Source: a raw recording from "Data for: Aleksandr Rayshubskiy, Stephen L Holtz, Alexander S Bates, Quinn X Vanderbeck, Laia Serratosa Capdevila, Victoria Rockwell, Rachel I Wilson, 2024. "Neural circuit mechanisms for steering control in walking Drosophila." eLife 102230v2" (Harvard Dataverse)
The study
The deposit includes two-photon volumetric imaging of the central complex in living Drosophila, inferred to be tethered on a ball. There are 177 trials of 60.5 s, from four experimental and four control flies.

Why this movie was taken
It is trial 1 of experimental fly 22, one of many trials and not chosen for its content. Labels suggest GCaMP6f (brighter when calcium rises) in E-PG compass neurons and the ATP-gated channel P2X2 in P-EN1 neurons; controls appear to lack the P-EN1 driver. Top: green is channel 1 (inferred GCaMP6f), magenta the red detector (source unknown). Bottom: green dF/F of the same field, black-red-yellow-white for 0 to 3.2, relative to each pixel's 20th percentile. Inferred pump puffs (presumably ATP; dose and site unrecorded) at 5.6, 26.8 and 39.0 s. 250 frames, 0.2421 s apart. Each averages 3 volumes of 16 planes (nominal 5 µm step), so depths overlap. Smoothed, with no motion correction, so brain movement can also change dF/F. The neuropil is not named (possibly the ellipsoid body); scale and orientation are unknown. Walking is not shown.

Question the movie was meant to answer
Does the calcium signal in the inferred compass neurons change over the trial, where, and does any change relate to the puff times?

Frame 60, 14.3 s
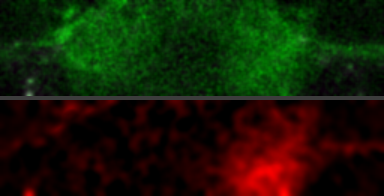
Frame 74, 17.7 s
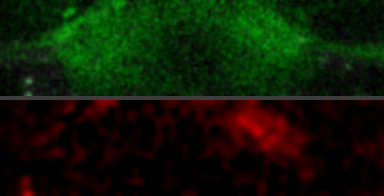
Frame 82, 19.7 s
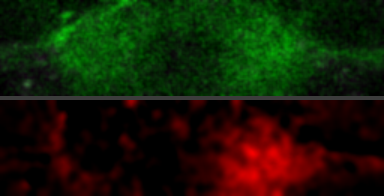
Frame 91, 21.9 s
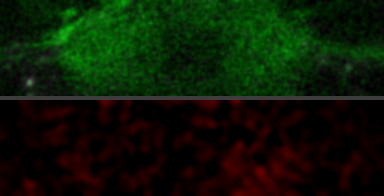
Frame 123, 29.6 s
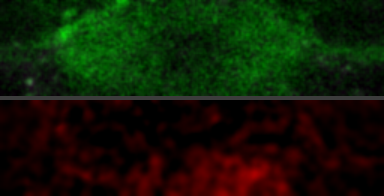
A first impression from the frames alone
The flank left by the bump appears to fall below its own no-bump level, suggesting active suppression. Seen: with the bump elsewhere (24.1, 25.8, 27.5, 55.2 s), a large part of the usual flank is uniformly at the dF/F floor. When no bump is visible (about 50 to 53.5 s), the same flank shows ordinary flicker above its 20th percentile. At 39.4 s a floor-level patch also lies just above the arc. If the flank were merely undriven, both states should look alike. Established: ring-attractor models and other work give the compass network broad inhibition. Inference: E-PG calcium may be pushed below its resting level only while a bump exists, so inhibition would scale with the bump. The display clips values below baseline, so the depth is hidden.

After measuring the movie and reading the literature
Compass flank dims when activity bump sits elsewhere
In one fly's brain compass, the region that usually lights up became about 10% dimmer than its own quiet level in 4 of 5 episodes when the activity bump sat elsewhere; whether it was actively suppressed or just lost a faint bump of its own was not tested.

Untested here: inhibition, voltage, single planes, walking and the rest of the ring. What follows establishes a dimming, not its cause.

The fly's compass (EPG) neurons form a ring where one bump of calcium activity marks heading. Here it often sits on the right flank. The first reader saw that flank go uniformly black in the dF/F panel when the bump was elsewhere and proposed suppression below rest.

The dimming is real in this movie. In the green panel the flank averaged 0.2007 with a lower-middle bump and 0.2254 with none visible, about 11% lower; 4 of 5 threshold-defined episodes show it, and a single frame at 43.8 s does not. Within those four it holds in every tested flank region, with and without registration. The upper edge and right tract do not dip. At 53.7-56.4 s the flank fell and recovered within about a second of the remote bump. Two of the four dips are far from any earlier puff. The reverse also holds: with strong flank bumps the lower middle falls from 0.104 to 0.079, then levels off, although those frames are mostly early.

Could processing have made it? Averaging three volumes and overlapping depths should blend light in rather than remove it, and contrast is fixed (inference). But axial movement is hidden by the projection, shifts of up to about 1 px occur, the unknown black offset affects the percentage, and dF/F clipping exaggerates the patch.

The meaning is less certain. The quiet excess lies mainly on the right flank and lower-right to lower-middle arc, where bumps recur; the left flank shows almost none and does not dip during the strongest right bumps. The simplest account is faint local activity that vanishes when a bump forms elsewhere. Against it, no quiet-state peak is visible, the quiet right flank follows background (0.74), sectors tend to co-vary positively, and the floor drifts in some regions. Tonic activity pushed down by inhibition remains possible; scaling could not be tested because remote bumps were similar in size.

One of five other movies repeats it, in one episode at trial start (fly17, 0.190-0.203 versus 0.232). The other four are weak, ambiguous or lack a usable comparison.

The source paper (PMC12279373) confirms the preparation; no passage found reports this dip. The nearest opened paper, PMC5440168, already expects distant EPG neurons to be suppressed. What is left is the same-place comparison of remote bump with no bump, in essentially one fly. A decisive test needs per-plane data, walking, all sectors, graded remote bumps and EPG voltage.

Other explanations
(1) Tonic EPG activity with no bump, actively pushed down by bump-dependent inhibition (the reader's reading): about 25%. For: reciprocal, time-locked dips; the lower middle dips more with stronger flank bumps over part of the range. Against: the left flank does not dip during the strongest right bumps in this fly or on average in fly17; excess is not ring-wide. Scaling of the flank dip is untested: four episodes with lower-middle levels of only 0.17-0.19. Inhibition cannot be told from lost excitation.
(2) Movement or focus change: about 8%. For: no motion correction in the source display, shifts up to about 1 px, flank-background correlation when quiet. Against: dips survive registration and a regression with shifts; upper edge and tract do not dip. Axial movement is not excluded.
(3) Display or baseline artefact: about 4%. The dip is in the green panel, not only dF/F; the uniform black patch exaggerates it.
(4) Bleaching or drift: about 4%. Dips last 0.5-3 s and recover; fly17's single repeat is less protected.
(5) Direct puff effect: about 4%. Two of four dips (36.6-37, 54.2-56.2 s) follow no puff within 9 s.

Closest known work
Nearest opened: PMC5440168 (passages): fly E-PG/P-EN imaging and a rate model with recurrent inhibition; it says activity in distant E-PGs is likely to be suppressed, citing Kim et al. 2017. Same: suppression away from the bump. Left as new: only the same-place comparison of remote bump against no bump, in one fly plus one episode in another.
PMC9286743 (passages): model with global inhibition; describes Kim et al. 2017, where local optogenetic activation moved the bump. Differs: simulation; what disappears is a bump, not a resting level. Kim et al. 2017 was not opened.
PMC12279373 (passages): source paper, same preparation; no dip found reported.
PMC10166860 (passages): zebrafish heading cells with anticorrelated partners and reciprocal inhibition. Differs: another animal; those cells are GABAergic.
PMC12724720 (passages): GABAergic visual ring neurons inhibit EPGs; a possible source, no below-rest comparison found.
PMC8356802 and PMC7753972 could not be opened.

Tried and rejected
Generic high- versus low-bump block maps showed almost no dips (lowest -3% here, -7.5% in fly17); they mixed bump positions, so named regions and epochs were used. Sector correlations at 47.5-53.4 s did not show a faint bump; they are few and noisy and lean against my reading.
The cross-movie partial regression was mixed. Negative slopes outside the null with raw changes of 0 to -5%: fly17 right to top and lower-middle to top, fly23 trial 7 right to left, left to right and lower-middle to top, fly19 right to left, control fly02 lower-middle to left. Neighbouring sectors and fly23 trial 24 gave positive slopes. Here, right to left was inside the null. These are not counted as repeats.
Movement, bleaching and clipping were tested as causes and judged unlikely, not excluded.

